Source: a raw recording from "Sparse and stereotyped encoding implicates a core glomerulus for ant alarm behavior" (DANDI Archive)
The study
The authors image odour-evoked calcium signals in the antennal lobe of living clonal raider ants (Ooceraea biroi), giving alarm pheromones, general odorants or paraffin oil (negative control), to ask how alarm pheromones are represented across glomeruli and how alike this is between individuals.

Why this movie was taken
It is one of many recordings, from the one-sided alarm pheromone set. A worker aged 92-99 days (ObirOrco-QF2, 15xQUAS-GCaMP6s, ie1-DsRed) received 12% 4-methyl-3-hexanol, an alarm pheromone, from 2.3 to 7.3 s. GCaMP6s in olfactory sensory neuron axons brightens as calcium rises. Two-photon, right antennal lobe; up is lateral, right is anterior, though the picture may be rotated or mirrored. Left panel: fluorescence, dim planes brightened. Right panel: largest dF/F among planes against the first two volumes, black 0% or less, white +161%; falls are not shown, and tissue movement or depth drift can cause speckle, patches or bright edges. Maximum projection of 8 of 33 planes (35-140 µm deep, 15 µm apart), so depth is lost; sideways movement corrected, bleaching not. 40 frames, about 1.2 s apart, 0 to 47.18 s; 0.385 µm per pixel.

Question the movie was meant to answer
Does fluorescence in the antennal lobe change around the odour pulse, and if so where, when and for how long?

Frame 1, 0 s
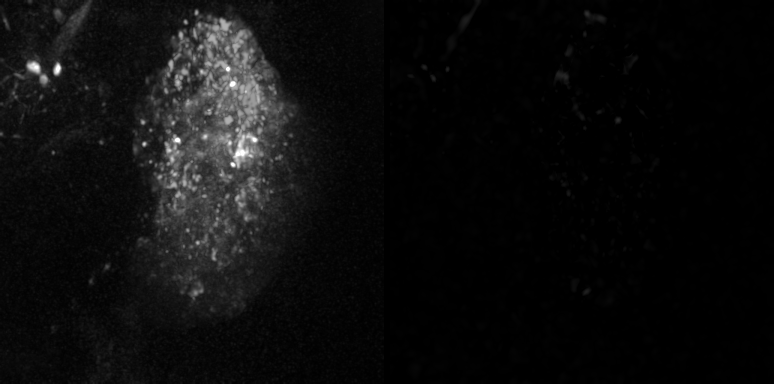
The antennal lobe is the ant's first olfactory relay. Olfactory sensory neurons in the antenna, most of which pair a chosen odorant receptor with the co-receptor Orco, send their axons here. In insects generally, axons sharing a receptor converge on the same glomerulus, where they synapse onto projection neurons and local interneurons; clonal raider ants have about 500 glomeruli. When an odorant opens the receptor channels, spikes reach the terminals, calcium enters, and GCaMP6s brightens. This signal therefore reports sensory input rather than the output of the lobe. The experiment asks whether 4-methyl-3-hexanol, which warns nestmates of danger, excites a few glomeruli or many.

Now, about 2 s before odour, the axon terminals are at rest. Resting GCaMP6s fluorescence outlines an elongated lobe packed with small, rounded compartments, probably glomeruli, with many crowded toward its lateral end; because depths are superimposed, neighbours may overlap. The few intense spots may be axon bundles or strongly expressing structures, and brightness here does not by itself mean activity. Outside the lobe, a few bright bodies lie among fine processes, possibly other labelled neurons. The dF/F map shows only faint specks, but this volume helps define the baseline, so a near-zero change is expected and does not rule out steady spontaneous firing.

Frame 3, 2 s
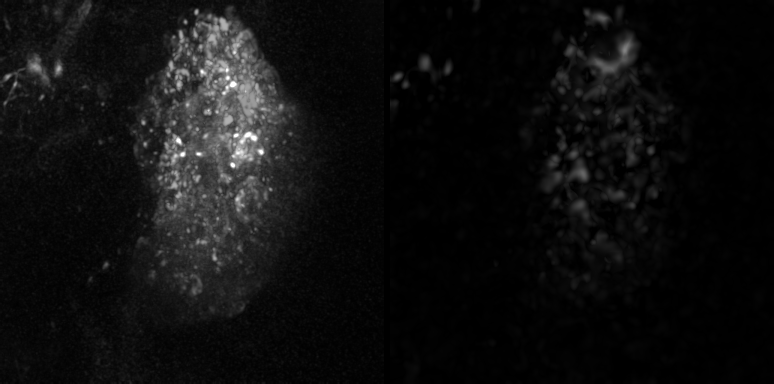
The brain has probably shifted in depth just as the odour pulse begins, so this interval gives no clear evidence yet that the sensory axons have responded. Between the second and third volumes, weak dF/F speckle spreads over much of the lobe, and the bright bodies outside it change too: they dim while neighbouring processes come into view. Inside the lobe, the set of intense spots and ring-like outlines also changes. A calcium rise would brighten terminals in place, whereas movement through the focal planes swaps one set of structures for another. The ant may have moved its muscles or pumped haemolymph, perhaps startled by the pulse, but that is a guess.

The strongest change is a crescent around a dark centre near the lateral tip. It could be an early response in one or a few glomeruli, or the edge of displaced tissue. A true odour response should grow and persist at the same site over the next volumes, then decay.

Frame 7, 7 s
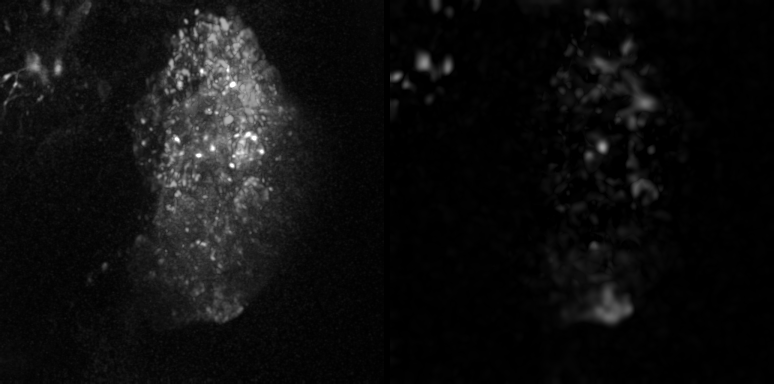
Sensory axons probably begin to respond at about 7 s, just as the odour pulse ends. Within one volume, terminals brighten at three separate places: the anterior edge of the lobe's lateral half (from about 10% to 55% dF/F in its brighter part), a ring-like outline farther medially on the anterior side, and the medial end. Raw fluorescence rises at all three, while speckle over the rest of the lobe falls, so calcium entering a few glomeruli explains them better than movement. Another trial of this odour in the same ant lights the same three sites at the same time. The lag of nearly 5 s after the valve signal probably reflects delivery to the antenna: in a related study with this preparation, the first five volumes served as baseline because responses had typically not begun (PMC11265976).

The small pair in the middle of the lobe is weaker evidence. Its brighter spot is faint at about 4 s and clear by 5 s, before the other sites, and the repeat trial shows it only weakly, so a bright axon bundle drifting into focus is at least as likely. The crescent at the lateral tip holds until 6 s without clear growth, then drops to about a third in one volume as other displaced structures fade, so it is probably movement. So is the brief flash along the medial margin at 5 s. No widespread activation is evident.

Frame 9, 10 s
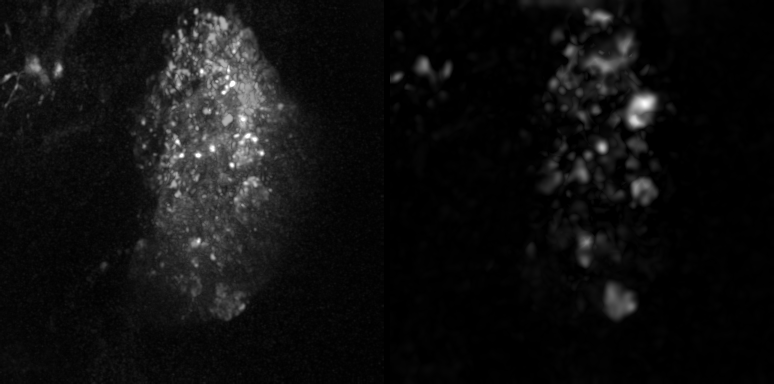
Odour-driven calcium is building in a small set of glomeruli. At the anterior edge of the lobe's lateral half, a faint patch at 7 s becomes the brightest dF/F signal by 8 s and a rounded, two-part domain by 10 s, its brighter lobe rising from about 55% to 135%. That compact growth in place fits axons converging on one or two neighbouring glomeruli. The ring farther medially fills in to about 60%, and the patch at the medial end reaches about 50% and takes a compact outline. By 10 s a small pair in the medial half joins them.

Raw fluorescence brightens at these places too, most clearly in the medial lobe of the anterior domain, with no matching loss beside it, which displaced tissue would tend to show. The same places also brighten at this time in a second trial from this ant. Such a sparse pattern is expected, since alarm pheromones excite only a few of the roughly 500 glomeruli (PMC11265976). The signal grows after the valve closes, probably because odour reaches the antenna late or lingers there.

The central spot stays bright but changes little, so its origin remains unsettled. The lateral-tip crescent is back by 8 s after dimming at 7 s, and speckle spreads, so some movement continues alongside the response.

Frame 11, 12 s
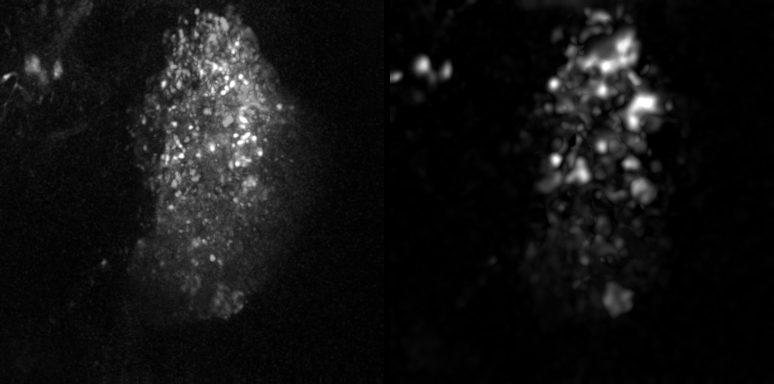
The brain probably shifts in depth between 11 and 12 s, so the sudden spread of high dF/F is weak evidence for a wider sensory response. Little changes from 10 to 11 s. Then, within one volume, many spots across the lobe's lateral half and middle brighten, and the set of intense spots in raw fluorescence is replaced. The bodies outside the lobe also gain dF/F while their fine processes fade, which odour-driven receptor axons would not explain. The lateral-tip arc, present since 8 s, nearly doubles with them, consistent with tissue moving into focus.

Under this shift, the odour response continues. The two-part anterior domain holds through 11 s and reaches about 150% in its brighter lobe at 12 s, though its outline changes; some of that last step may be displacement. The anterior ring and the medial patch, which rose with it after 7 s, stay up with little change. Sites that respond to odour were therefore already bright before the brain moved, which separates them from the many that appear only with the shift. The small pair in the medial half fades by about half, through lost focus or falling calcium.

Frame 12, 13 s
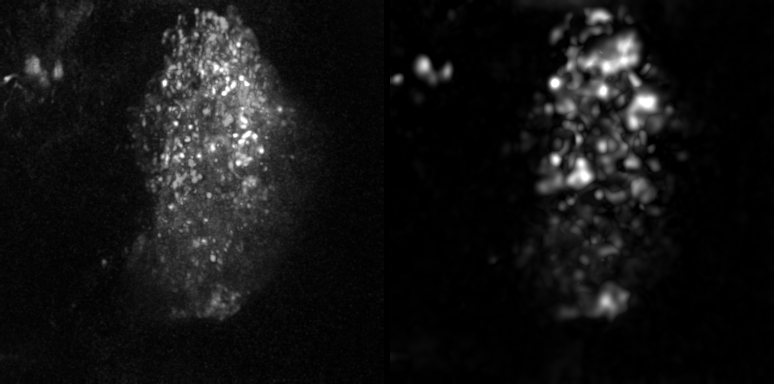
The brain has probably settled near the displaced position it reached at 12 s, with some further drift, because most of the high dF/F pattern holds rather than reverting. The bodies outside the lobe also stay raised, so the widespread sustained signal cannot be read simply as receptor axons firing almost 6 s after the valve closed.

Within the lobe, the changes are uneven. A three-lobed domain on the posterior side of the middle brightens while keeping its shape, as terminals in one or a few small glomeruli might if calcium were still rising. However, it became prominent during the shift, and new spots and curved outlines appear around it. In another trial from this ant, with a different alarm pheromone, the same domain and the lateral-tip arc brighten before any odour response and stay up, so displacement is the better explanation. The medial patch, one of the responding sites, gains a bright core as a strip appears along the lobe's medial margin, so movement is now reshaping it.

The two-part anterior domain dims slightly but stays put. That could be the first sign of calcium clearance, though one volume is too little to tell decay from drift.

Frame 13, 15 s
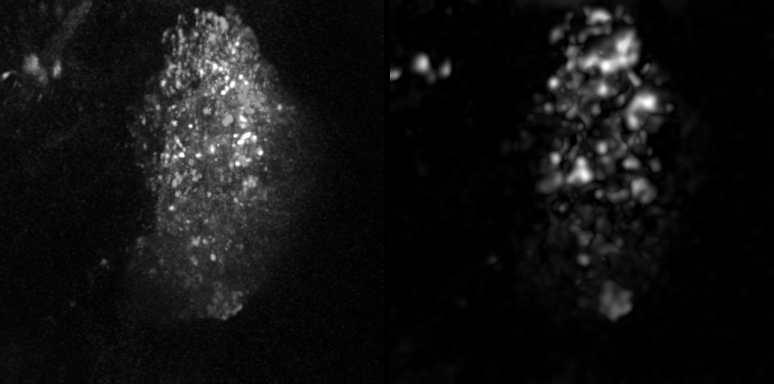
The lobe is probably drifting part of the way back toward its earlier depth, because the high dF/F softens at many sites together. The bodies outside the lobe dim a little as well, and a fine process near them becomes visible again in the raw fluorescence. At the medial end, the responding patch loses its bright core and the strip along the margin nearly vanishes, so those two features were probably displacement laid over a calcium signal that remains.

Calcium clearance from sensory terminals may contribute. The two-part anterior domain falls to about 85% of its 12 s level but keeps its outline, as expected if calcium is slowly leaving terminals in one or two glomeruli about 7 s after the valve closed. The anterior ring, now a rounded, two-lobed domain, barely fades. If both signals are calcium, it is clearing at different rates in different glomeruli, though uneven drift could produce such differences too. The three-lobed posterior domain also keeps its shape but no longer brightens, weakening the idea that its calcium was still rising.

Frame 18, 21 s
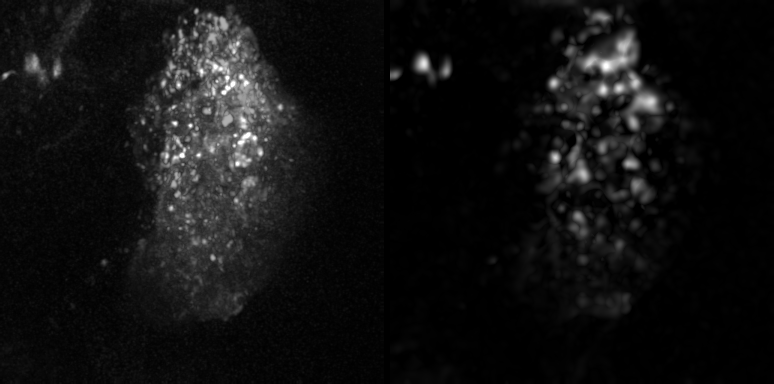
Calcium is probably clearing slowly from the odour-responsive terminals while the lobe rocks in depth around them. The brighter part of the anterior domain falls from about 125% at 15 s to 80% at 19 s and is still near 95% at 21 s, so an overall decline shows through the rocking. The patch at the medial end fades more quickly, with brief returns, and is nearly gone by 21 s. The anterior ring declines only slightly. Such gradual fading from sites that rose together after 7 s fits odour-driven calcium, with different rates in different glomeruli.

Movement still shapes the volume-to-volume changes. At 19 s the anterior domain and the bodies outside the lobe dim and then partly recover, while the three-lobed posterior domain does the opposite, brightening and then fading. Receptor axons alone would not link these sites this way, but a lobe tilting through the focal planes could. The medial patch also changes outline between volumes. The lateral-tip arc stays well above baseline throughout, as the outside bodies do, so those persistent signals point to a lasting shift from the baseline position rather than to new sensory input.

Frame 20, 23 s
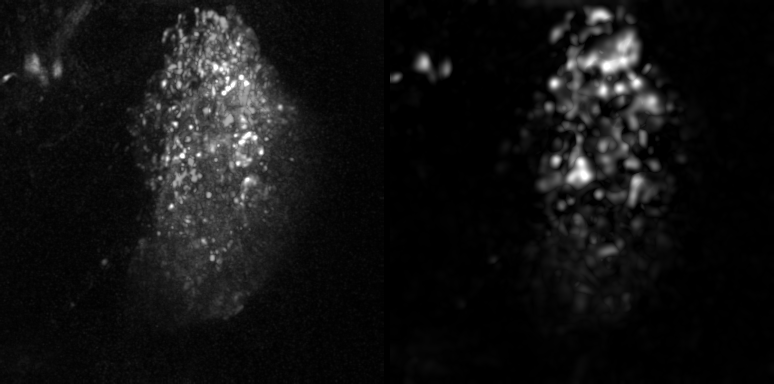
The lobe is probably still tilting through the focal planes, because sensory terminals at different sites change in opposite directions about 15 s after the valve closed. The three-lobed posterior domain brightens sharply by 22 s and holds at 23 s. A late burst of calcium in one small glomerulus could do this. However, it keeps the same lobed outline each time it returns, and raw fluorescence shows a cluster of rounded compartments coming into view there, which favours displacement. The lateral-tip arc brightens by 23 s, showing no sign of calcium clearance.

The odour-responsive sites carry a mixture of clearance and movement. The anterior two-part domain dims and shrinks to roughly half its 12 s peak; the tilt may contribute, but the fall continues a decline under way since 13 s and so also fits calcium leaving the terminals. The anterior ring becomes an elongated strip without losing signal. The patch at the medial end sharpens briefly and then vanishes, probably displacement acting on a signal that had already nearly cleared. The bodies outside the lobe dim and partly recover, but the anterior domain does not follow, so the two are not tightly linked.

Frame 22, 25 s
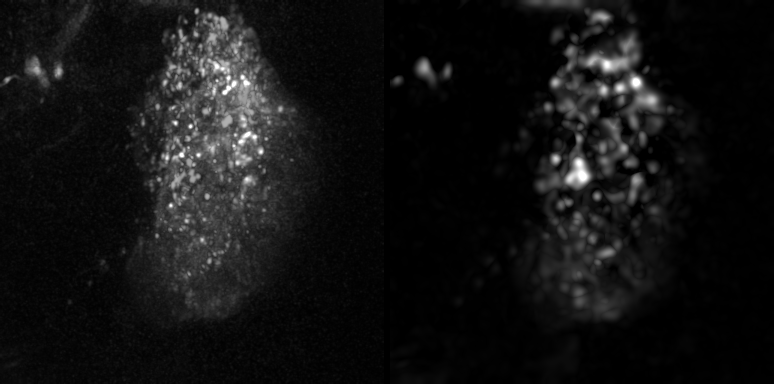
The antennal lobe has probably shifted through the focal planes again, mostly between 24 and 25 s, so this is not clear evidence of new sensory input about 18 s after the odour ended. Diffuse dF/F spreads through the medial end from 24 s, where raw fluorescence becomes hazier and the lobe's edge changes. By 25 s a blurred band beyond the lateral tip, outside the lobe, where terminals should not respond, roughly doubles; it had flashed there at 6 s too.

The lateral-tip arc holds at 24 s, then dims unevenly by 25 s, its medial rim outlasting the rest. Calcium clearance could contribute, but a fall limited to one volume, coinciding with these changes at the lobe's edges, fits displacement better. The anterior domain dims slightly as a spot beside it brightens.

The three-lobed posterior domain barely changes. Having stayed bright since 22 s, it does not look like one brief calcium burst, but sustained calcium or a steady local displacement could explain it.

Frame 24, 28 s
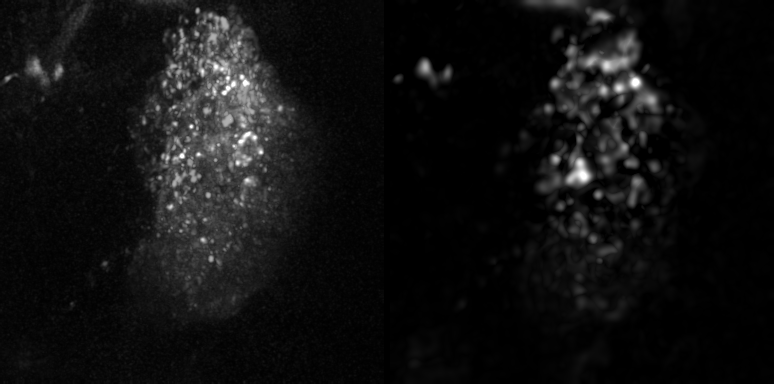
The antennal lobe is probably rocking through the focal planes again about 21 s after the odour ended, so the sensory axons show no clear new response. At 27 s the three-lobed posterior domain dims while the elongated strip across from it, on the anterior side, brightens; by 28 s both have largely reversed. Independent receptor inputs could do this by chance, but a tilting lobe explains the paired reversal more simply, and it resembles the earlier exchanges at 19 and 22 s.

The diffuse dF/F at the medial end fades by 27 s and is faint by 28 s. Calcium clearance could be that fast, but the haze in raw fluorescence recedes too, so I still favour displaced tissue.

At the lateral tip, the arc's dim interior partly fills by 28 s. Rising calcium in the terminals is possible, but the band outside the lobe dims and returns over the same volumes, suggesting movement. The bodies outside the lobe stay raised, so the lobe has probably not returned to its baseline position.

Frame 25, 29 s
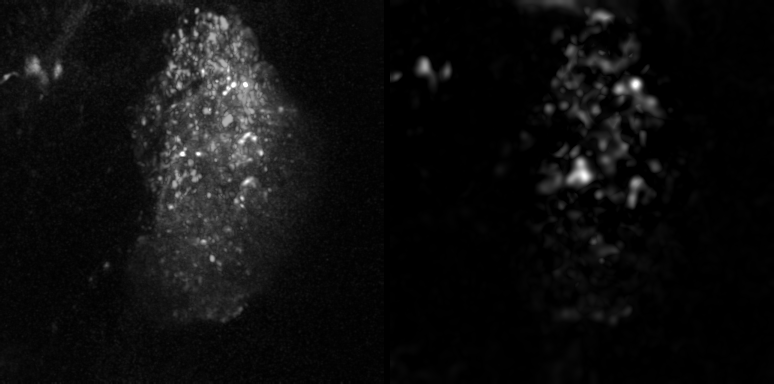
The antennal lobe has probably moved part of the way back toward its baseline depth about 22 s after the odour ended, because dF/F falls at many sites within one volume. The lateral-tip arc loses about two thirds of its signal, and the row of spots beside it fades with it. Calcium clearing from the terminals could contribute, but raw fluorescence also changes its set of intense spots, and a row of small structures emerges along the medial margin, favouring displacement. The band outside the lobe dims only by about a quarter, so the tissue beyond the tip has not moved back as far.

A few compact sites resist this fall. The three-lobed posterior domain and the bright spot beside the anterior two-part domain fall less than the arc, while the elongated anterior strip holds its level. Sustained calcium in a few glomeruli is possible, most plausibly in the strip, which replaced the odour-responsive ring; tissue still out of register would look similar. The strip holds while the posterior domain dips only modestly, so the paired tilt I proposed at 28 s is too simple. The bodies outside the lobe remain raised, so the return is incomplete.

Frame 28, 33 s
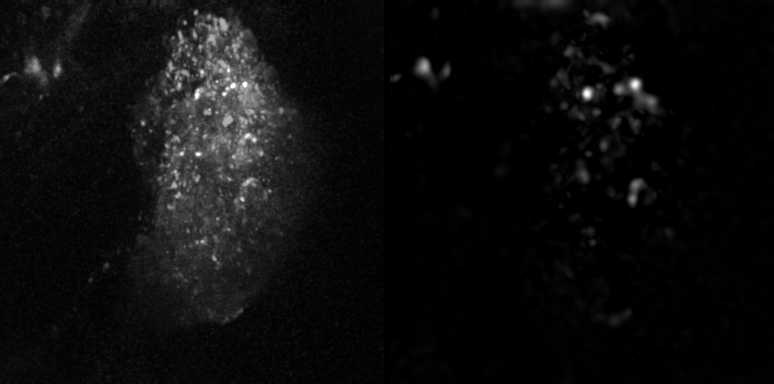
The antennal lobe has probably lurched in depth and then settled closer to its baseline position, about 25 s after the odour ended. By 30 s the three-lobed posterior domain dims. At 31 s the lateral-tip arc flares and fills in, with a row of spots beside it; by 33 s nearly all of this is gone. A burst of sensory input could recruit neighbouring glomeruli, but the odour-responsive terminals in this lobe needed many seconds to fade, so displacement fits better. The posterior domain collapses in the same volume, weakening the case for sustained calcium there.

The anterior domain, now about a quarter of its peak, survives beside its adjoining spot, as does the elongated anterior strip, now hooked. Lasting calcium in these odour-responsive sites remains possible, but the outside bodies also stay raised, so some tissue may still be out of register.

The clearest new event is a compact spot in the posterior lateral half. It emerges by 30 s and climbs steadily through 31 and 33 s, in dF/F and raw fluorescence alike, even as the surrounding pattern flares and collapses. That steady climb, unlike its neighbours' flicker, could be spontaneous calcium in a small glomerulus or an axon bundle, although a bright structure drifting into focus could look similar.

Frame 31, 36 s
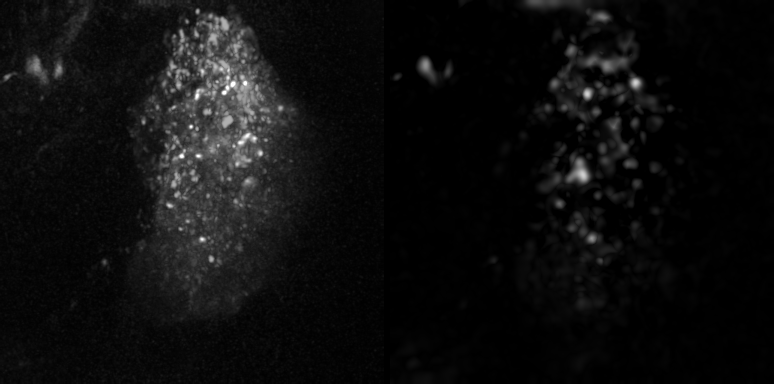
The antennal lobe probably comes closest to its baseline position at 34 s, then is displaced again by 36 s, nearly 29 s after the odour ended. At 34 s almost all sensory terminals are near baseline dF/F, so no widespread calcium rise has outlasted the pulse. Within one volume at 36 s, the lateral-tip arc, the three-lobed posterior domain and scattered spots return together, while the hooked anterior strip vanishes. A burst of receptor input could brighten many glomeruli, but the familiar outlines, a new set of intense spots in raw fluorescence, and a stronger band outside the lobe favour displacement.

The 34 s volume best tests for lasting signals. The anterior domain survives there but fades by 35 s, perhaps as calcium clears; its adjoining spot and the compact posterior-lateral spot persist longer. The outside bodies stay raised even at 34 s, so they are a poorer guide to the lobe's position than I assumed.

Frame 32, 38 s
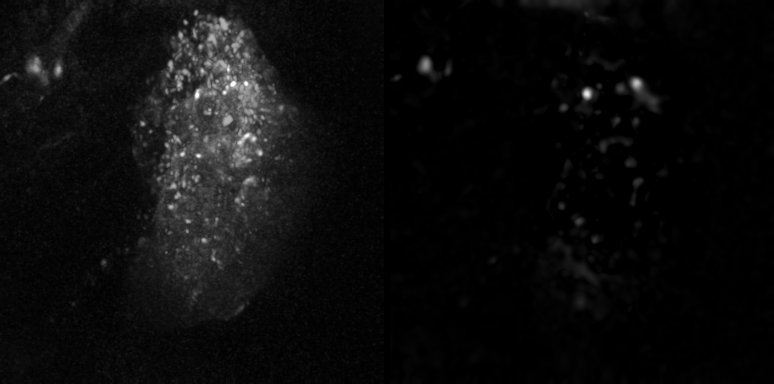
The antennal lobe has probably swung back toward its baseline depth about 30 s after the odour ended, undoing the displacement at 36 s. Within one volume the lateral-tip arc almost vanishes, the three-lobed posterior domain disappears and most scattered spots fade, while the band outside the lobe weakens and a fine process near the outside bodies sharpens in raw fluorescence. Calcium would probably not clear from so many sensory terminals together, when the odour-responsive sites took many seconds to fade, so their joint return at 36 s was not a burst of input.

Two compact spots, the posterior-lateral one and the one beside the anterior domain, stay bright through both positions. Sustained calcium in a few terminals could do this, but they became prominent after the odour response had begun to fade, making a direct odour response unlikely. A thin tail extends again from the second spot toward the place where the anterior domain faded, but the domain itself stays near the low level it reached at 35 s, so calcium clearance there remains the likeliest reading. Diffuse dF/F toward the medial end strengthens slightly, so the return is incomplete.

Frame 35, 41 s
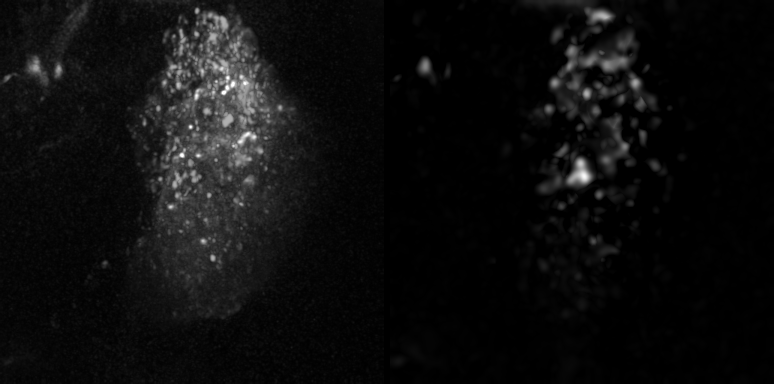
The antennal lobe is probably swinging back and forth in depth nearly 34 s after the odour ended, so the sensory axons show no convincing new response. At 39 s a chain of patches on the posterior lateral side and an irregular patch in the anterior middle light up. Both largely vanish by 40 s, when the thin curved outline seen at 38 s returns, then reappear at 41 s with nearly the same shapes. GCaMP6s in terminals would be unlikely to clear and refill so exactly from one volume to the next.

By 41 s the three-lobed posterior domain, preceded by a faint patch, becomes the brightest signal, and the lateral-tip arc refills. A spontaneous burst in one glomerulus could add to the domain's rise, but its familiar outline and the many simultaneous changes favour displacement. The 41 s pattern combines features of 39 and 40 s, perhaps because depths moved unequally. The compact posterior-lateral spot, steady until 40 s, now dims, through calcium clearance or loss of focus.

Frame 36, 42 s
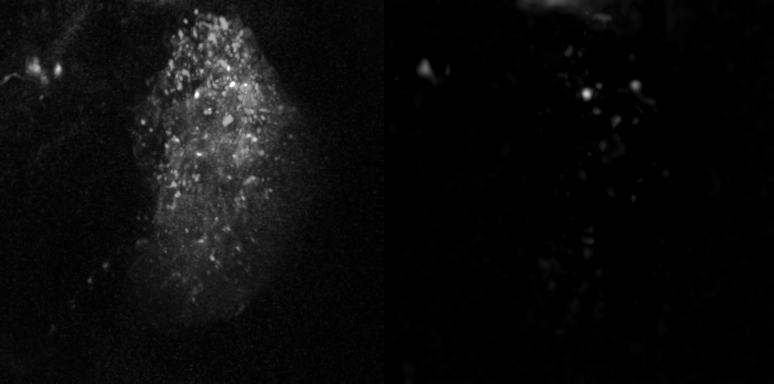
The antennal lobe has probably swung back close to its baseline depth nearly 35 s after the odour ended, leaving most sensory terminals with no detectable calcium rise, including the anterior domain that responded to the odour. Within one volume the three-lobed posterior domain, the lateral-tip arc and the posterior-lateral chain all but vanish, and only a faint trace of the anterior middle patch remains. Raw fluorescence changes its set of intense spots too, so displacement explains this better than calcium clearing from so many unrelated terminals at once.

The compact posterior-lateral spot brightens again in the same place, so its dimming at 41 s was more likely lost focus than clearance. The anterior spot and its tail remain visible but lose about half their dF/F in this volume, so part of that signal depends on position as well. Sustained calcium in a few terminals or small labelled structures still out of register could explain what is left of both. The band beyond the lateral tip strengthens as the arc disappears, so these two do not always move together as I had suggested.

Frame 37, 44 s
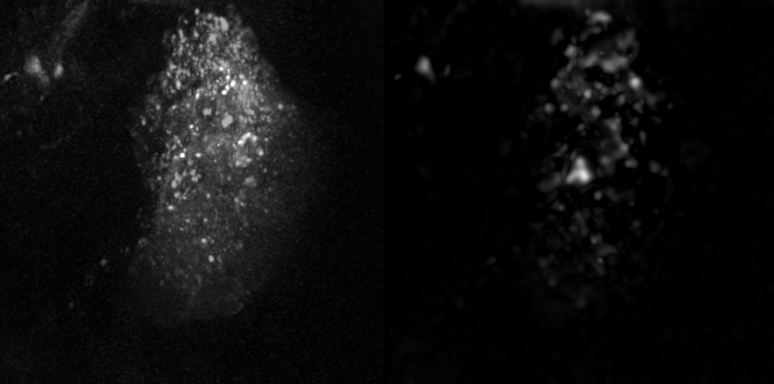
The antennal lobe has probably been displaced through the focal planes again, about 36 s after the odour ended. Within one volume the three-lobed posterior domain returns as the brightest signal, along with the lateral-tip arc, the anterior middle patch and scattered spots reaching into the medial half. A spontaneous burst of receptor input could brighten many terminals, but these familiar outlines have now vanished and returned together several times. Raw fluorescence agrees: a new set of intense spots appears within the lobe, while outside it the fine process beside the bright bodies fades and a broader one comes into view.

The compact posterior-lateral spot dims in place, as it did at 41 s when the other sites brightened. That repeated opposition favours a small structure shifting slightly in focus over calcium clearance; raw fluorescence keeps most of its brightness there. The anterior spot does the reverse, more than doubling after its fall at 42 s, so its brightness also follows position, though some lasting calcium there remains possible. The band beyond the lateral tip weakens as the arc returns, reversing their exchange at 42 s.

